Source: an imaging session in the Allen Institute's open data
# A motor cortex neuron that saves its bursts for when the water is out of reach

For 21 minutes, one neuron in a mouse's motor cortex controlled the animal's water supply. Whenever the cell was active, a motor pulled a drinking port towards the mouth. The mouse won 117 of 121 completed trials, so one might expect the neuron to have become much more active. It had not. It produced 4.1 bursts a minute at rest and 5.2 during the task, a smaller proportional rise than in 15 of its 21 recorded neighbours.

What differed was timing. While the port was away, the cell burst at three times its resting rate. Once the port arrived, it fell to a tenth of that resting rate and stayed there until the port left again. This switch worked from the first trials. Bursts then grew more frequent, without bringing the water any sooner.

## The circuit and the task

Layer 2/3 of motor cortex is a network of interconnected excitatory cells, held in check by local inhibition. It receives input from sensory cortex and thalamus and feeds the deeper layers that send commands out of the cortex. Tying reward to one of its cells, the "conditioned neuron", makes it possible to know exactly which activity earns the reward.

The 22 cells described here lay 125 micrometres deep in the primary motor cortex of a head-fixed male mouse, about 15 weeks old. Its excitatory neurons made GCaMP6s, a protein that brightens when spiking lets calcium in. The cells were imaged about 19 times a second, for 4.4 minutes at rest and then through the task. A "burst" here means a distinct brightening of at least 75% of a cell's baseline. It probably reflects several spikes, and isolated spikes would mostly be missed.

Each trial had three phases. The wait began when the port withdrew, with a tone 0.18 seconds later. The conditioned neuron then had ten seconds to bring the port 6 millimetres back, and the brighter the cell, the faster the port moved. Once it arrived, the first lick released water, and drinking lasted a little over two seconds. A pause followed, with the port still in reach if the trial had been won. The pause began with a blue light lasting a random one to three seconds, and it was extended if the neuron was still active.

In a larger study of this task, mice raised the conditioned neuron's response 2.2-fold within 40 trials, while most surrounding cells changed little (Daie and colleagues, 2026, bioRxiv preprint, PMC12991118). That study deliberately chose cells that responded only weakly to the start of a trial. The present mouse's training history is not recorded here. It licked promptly from the first trial, so it probably knew the routine.

## What this session shows

### 1. The port's withdrawal releases the neuron

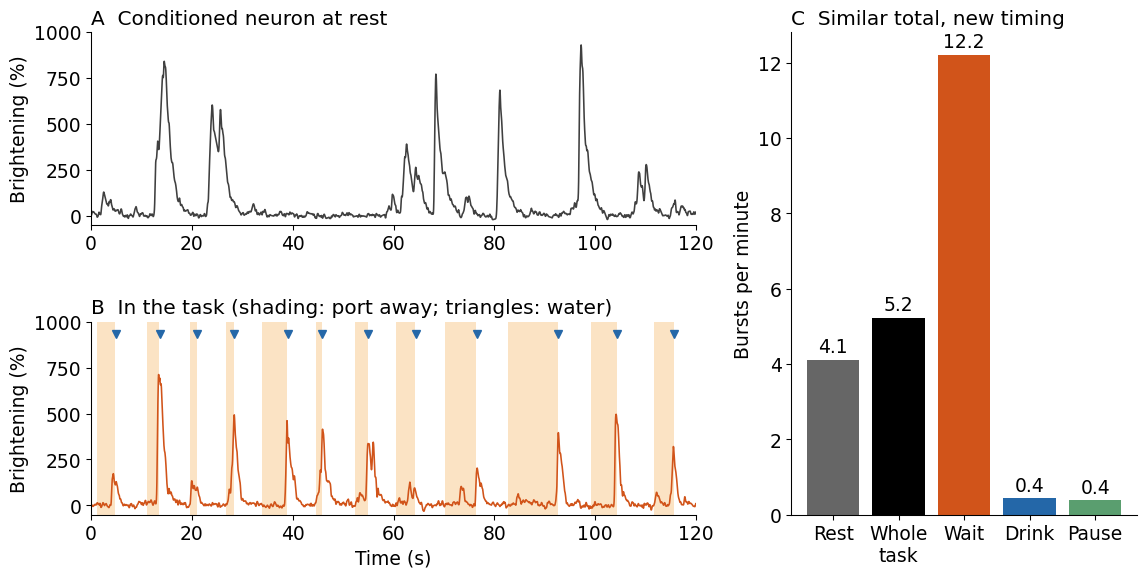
*The conditioned neuron during the busier half of the rest period (A) and two minutes of the task (B). The rates in C cover the whole recording.*

Waiting took up 41% of task time but held 106 of the neuron's 111 bursts. The cell burst 12.2 times a minute during the wait, and 0.4 times a minute during both drinking and the pause. Its average brightening was about the same in the task as at rest, 47% against 53%. Even in the first ten trials, all seven clear bursts fell in the wait.

A burst usually ends the wait, so a cell that merely needed several seconds to recover could give a similar pattern. Two observations argue against this. At rest, bursts often came in quick succession, and when that activity is played through a model of the task, only 45% of them fall in the wait. And because pauses varied in length, the same interval after a reward could find the mouse either still pausing or already waiting. Between 5.5 and 7.5 seconds after water, the neuron burst 27 times if the port had withdrawn. If it had not, the neuron never burst, although about 16 bursts would be expected at the waiting rate. Bursts were just as rare in the part of the pause whose length the neuron could not influence.

The release was quick, although the first full burst typically took about three seconds. Average activity began to climb 0.1 to 0.2 seconds after the port started to withdraw, with no build-up beforehand. That is about when the tone sounded, so the port's movement is the more likely first trigger, though the margin is narrow.

The neuron therefore seems to follow the animal's situation, with one state for seeking the port and another for having it. The likely mechanism is a switch in its input: extra excitation during the wait, and inhibition or loss of drive afterwards. That input could well accompany a movement, such as whisking or bracing a forelimb, which was not measured here.

### 2. Bursts are briefer in the task than at rest

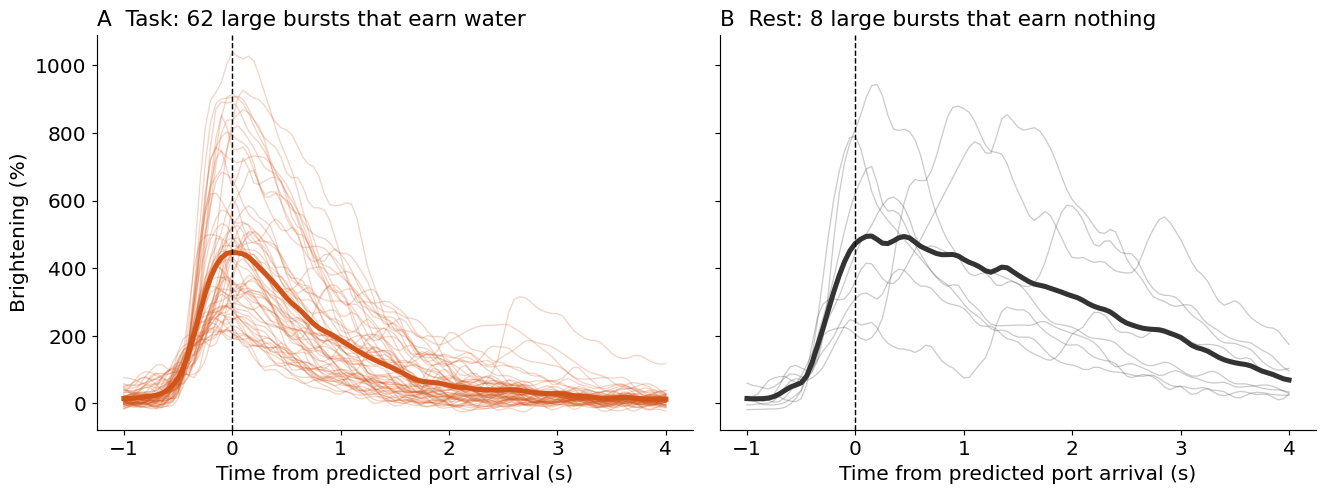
*Bursts of more than 200%, with their averages in bold. In both panels, zero is the moment when the burst would bring the port within reach. Short gaps in the resting recording are bridged.*

On most trials one burst did most of the work. The port typically arrived 0.6 seconds after the burst began, and 72% of its steps came in the final second. The first lick followed 0.1 seconds later. The cell often overshot: on 51 of 117 rewarded trials it passed the level that already drove the port at full speed.

Large bursts in the task peaked at the port's arrival, half of them within about 0.08 seconds of it, and then faded smoothly. That coincidence is partly built in, since the burst drives the port and takes about as long to rise as the port takes to travel. Around one second later, a median 42% of the signal remained. The eight large bursts at rest peaked a median 0.26 seconds after the equivalent moment and retained 78% (p < 0.001). Five of them kept climbing or surged again, while three faded much like task bursts. The gap persisted among bursts above 500% (49% against 81%, p = 0.04), so size alone does not explain it.

After the task program stopped during the last trial, the neuron produced three bursts in about four seconds, two of them near 800%. This resembles its resting clusters, but it happened once, and the port's position was no longer logged.

One guess is that the arriving port cuts the firing short. The taste of water is an unlikely cause, because the signal had usually stopped rising by the first lick. Touch from the approaching port, or the command to lick, could recruit local inhibition. Bursts did peak about 0.1 seconds sooner when the port was already well on its way, but those bursts also came later in the wait, which could explain the difference. The four large bursts outside logged waits were nearly as brief as rewarded ones, retaining 54%. Brief bursts might therefore be a general feature of the engaged state.

### 3. The neuron burst more often, but water came no sooner

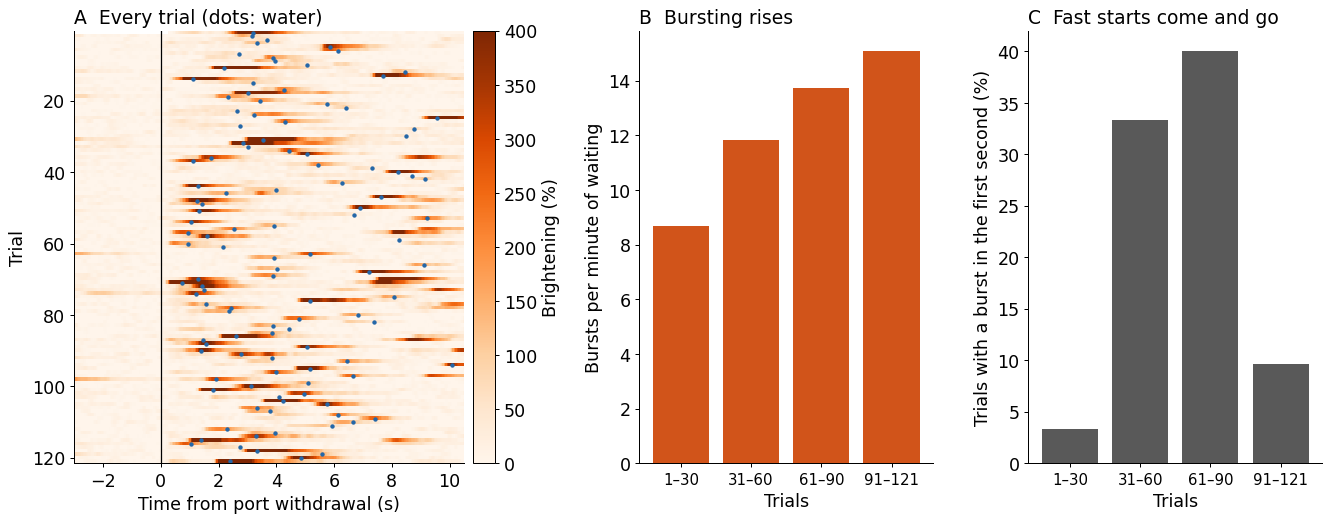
*The conditioned neuron on every completed trial (A), and two measures of its behaviour in each quarter of the session (B, C).*

Judged by its results, the mouse did not improve. It won its first ten trials. The median time from tone to port arrival was 3.6, 3.4, 3.6 and 3.7 seconds in the four quarters of the session.

The task was also forgiving. When the neuron's resting activity is played through a model of the port at its starting settings, it wins about two-thirds of trials, with a median wait near seven seconds. The same model closely reproduces the real arrival times. Much of the high success rate therefore needed no control at all, and the neuron's task behaviour roughly halved the wait.

Underneath the flat score, bursts during the wait became steadily more frequent: 8.7, 11.8, 13.7 and 15.1 per minute (p = 0.005 against shuffled trial order). The trend weakened when smaller events were included (p = 0.046), and average brightening during the wait did not rise reliably (p = 0.11). Bursts in the pause stayed rare throughout. The neighbours showed no general rise, averaging 3.9 bursts a minute in the first quarter and 3.0 in the last.

Meanwhile the task was getting harder. The cell's baseline glow dimmed by about 9%, and the threshold for moving the port was raised slightly. Together these lifted the threshold from about 30% to about 45% above baseline. Early on, small events and measurement noise could inch the port home, and 13 of the first 60 trials were won without a burst. None of the last 61 were. Yet the harder task concealed little. With the threshold held at its starting level, the same activity would have given median waits of 3.5, 2.9, 3.3 and 3.4 seconds, still no reliable improvement (p = 0.15).

Reinforcement of the neuron's inputs could have turned small events into full bursts. With one cell and no unrewarded control session, this cannot be separated from spontaneous drift. Nine of the 21 neighbours also changed their burst rate over the session, two upwards and seven downwards.

### 4. A faster solution appeared and was not kept

The best strategy would be to burst as soon as the port withdraws. The neuron did this for a while. It burst within the first second on 1 of the first 30 trials, then on 10 of 30, then on 12 of 30. In the last quarter it did so on only 3 of 31. Such unevenness is unlikely by chance (p about 0.001), although the pattern was noticed after the fact.

The loss came while the overall rate of bursting in the wait was still rising. Nor was there a sign of lost thirst, as the mouse gave about 11 licks per reward in every quarter. The length of the preceding blue light did not predict a fast start. Neither did the activity of any recorded cell just before the trial, once the number of cells is allowed for.

One guess is that two inputs can fire this neuron: a brief one triggered by the start of the trial, and a self-initiated one that can come at any time in the wait. The first may have strengthened and then faded while the second grew. With nearly every trial rewarded anyway, there was little pressure to keep the fast route.

### 5. Two neighbours share the neuron's schedule but not its burst size

Two other cells were just as strictly tied to the wait. One produced all 81 of its bursts there, and the other 97 of 104. The first responded to the port's withdrawal even on trials when the conditioned neuron did not burst early. The second rose sharply in the last 0.2 seconds before water. Both peaked with the conditioned neuron, so on average the three look like a tightly linked group.

Single trials suggest otherwise. Around the time of reward, the conditioned neuron brightened by 76% on its weakest third of trials and by 414% on its strongest third. Across that fivefold range, the first companion gave 73% and 71%, and the second gave 119% and 94%. The partnership also largely dissolved at rest. Large bursts of the conditioned neuron came with rises of 46% and 69% in the two companions during the task, but only 15% and 4% at rest.

The conditioned neuron is therefore unlikely to be driving these cells directly, and its light is not simply spilling into them. More probably all three receive input tied to the port's movement or to the mouse's preparation for it. Whatever sets the size of the conditioned neuron's burst is not shared with these two.

### 6. The task wakes the neighbours, and they divide the trial between them

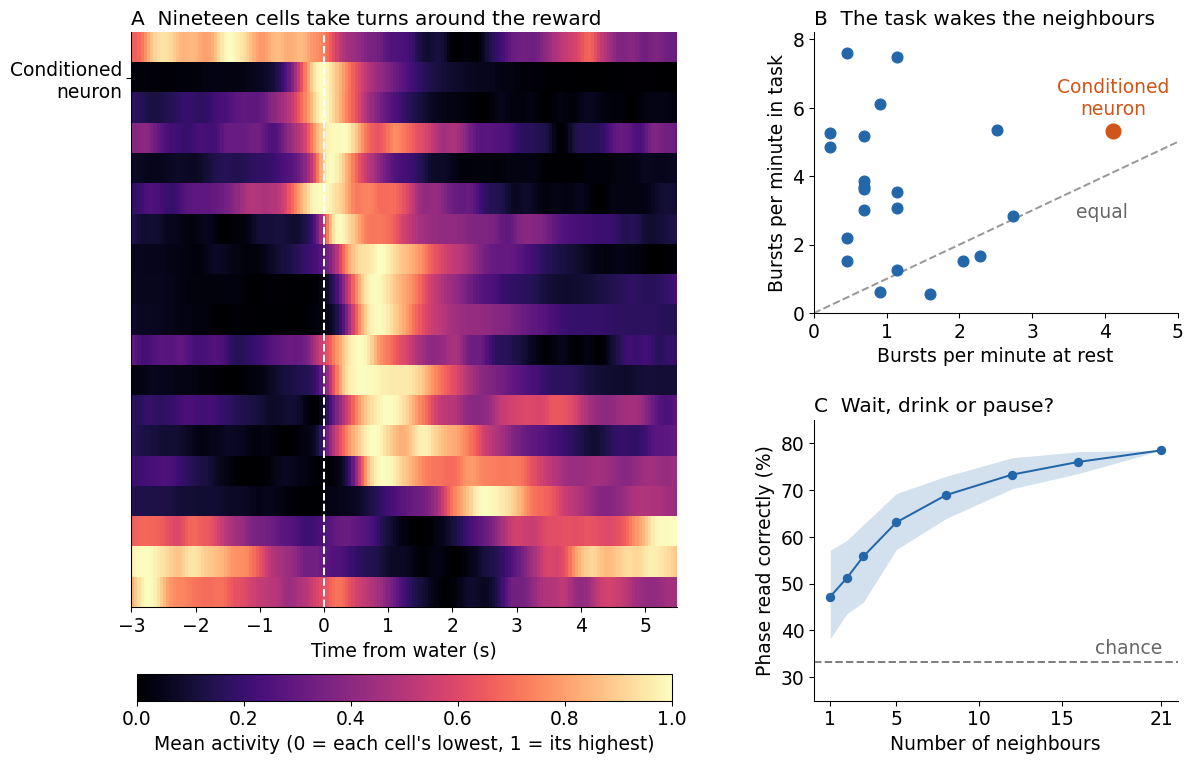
*A: the 19 cells with a phase preference, ordered using half of the trials and displayed using the other half. B: each cell at rest and in the task. C: accuracy on held-out stretches of the session; the band shows the spread across random sets of cells.*

The median neighbour went from 0.9 bursts a minute at rest to 3.5 in the task, and 15 of 21 more than doubled their rate. Activity remained sparse. On average, 3.5 of the 22 cells were more than 50% above baseline at any moment, against one at rest. The median burst was a brightening of 175%, and one in a hundred exceeded 800%. The typical pair of cells was essentially uncorrelated (0.01).

General arousal may contribute to this rise, but it cannot easily explain the order in which cells fired. Nineteen of the 22 cells burst unevenly across the phases, beyond what time-shifted copies of their activity produced. Seven favoured the wait, including the conditioned neuron. Nine favoured drinking and three the pause. The remaining three had no reliable preference and burst no more than about 1.5 times a minute.

The conditioned neuron reached half of its average peak 0.4 seconds before water. Three drinking cells did so 0.1 to 0.2 seconds after water, and four more at 0.4 to 0.5 seconds. Another followed at 1.7 seconds, just after licking usually stopped. Two pause cells rose at about 2.5 and 3.3 seconds, so the blue light, which always came on at about 2.3 seconds, may contribute to their activity. These time courses repeated closely between odd and even trials (median correlation 0.96).

Half a second of activity from one random neighbour identified the phase 47% of the time, where chance is 33%. Five neighbours gave 63%, twelve gave 73% and all 21 gave 78%. The conditioned neuron was among the best single cells, at 62%, helped by its role in ending the wait.

The brain itself shifted slightly during drinking, and that motion alone identified the phase 56% of the time. However, measured motion explained a median of only 4% of each cell's signal. Removing the fluctuation common to all cells left accuracy at 78%, so background glow is not the main source either. The sequence probably reflects different cells receiving different parts of the act: approach, tongue contact, rhythmic licking and stopping.

### 7. The balance among drinking cells shifts within twenty minutes

Some drinking cells follow licking even without water. The most dependable one responded to 85% of rewards, with an average brightening of 271%. It also brightened by 106% during 59 short bouts of unrewarded licking in the pause. Another gave 99% for rewarded licking and 1% for unrewarded licking. That cell may signal water, or it may need a longer bout, since unrewarded bouts had only about two licks in their first second against eight.

Although the number of licks held steady, the responses to a drink changed. From the first to the last quarter, two cells weakened, from 367% to 116% and from 161% to 41%. Two others strengthened, from 82% to 213% and from nothing to 182%. These were the four clearest changes (p = 0.002 to 0.05 across blocks of ten trials). The last cell, the one that ignored unrewarded licks, came and went, losing its response again for about twenty trials along the way. The dependable licking cell stayed constant.

Fading of the indicator cannot produce changes in both directions. The baselines of these four cells moved by less than 15% and the average imaging depth by less than a micrometre, which argues against their drifting out of focus. One possibility is that a stable signal for licking sits among cells that track slower variables, such as the novelty of the reward or the mouse's posture. Either way, the conditioned neuron was not the only cell to change over these minutes.

## What to take from it

The simplest account is that this patch of cortex already cycled through states for seeking, drinking and pausing. The conditioned neuron belonged to the seeking state, so it could do the job from the start. Reward may then have raised its chance of bursting within that state.

Other work offers a possible route for the switch. In the published version of this task, a pole on the port lets the whiskers sense its approach. In the whisker region of motor cortex, sensory cortex supplies strong ongoing drive, and about half of layer 2/3 cells reduce their firing as whisking begins (Neuron, 2016, PMC5196025). Touch and movement can thus turn such cells on and off quickly. Whether they do so here is a guess.

The evidence comes from one mouse and 22 hand-picked cells, so the fractions are not a census. The conditioned neuron was the most active cell at rest and may have been chosen for that reason, which would understate its rise in the task. The blue light is a further unknown. It was logged as photostimulation and the mouse had received an unidentified virus, so it may have acted on neurons directly. The mouse tended to lick after it went off, but no cell responded clearly to that moment, and the conditioned neuron was quiet before, during and after it.

The guess about how bursts end can be tested. If the arriving port cuts them short, they should stay brief when water is withheld. If the port were stopped halfway, the neuron should keep firing in the clusters it produces at rest.

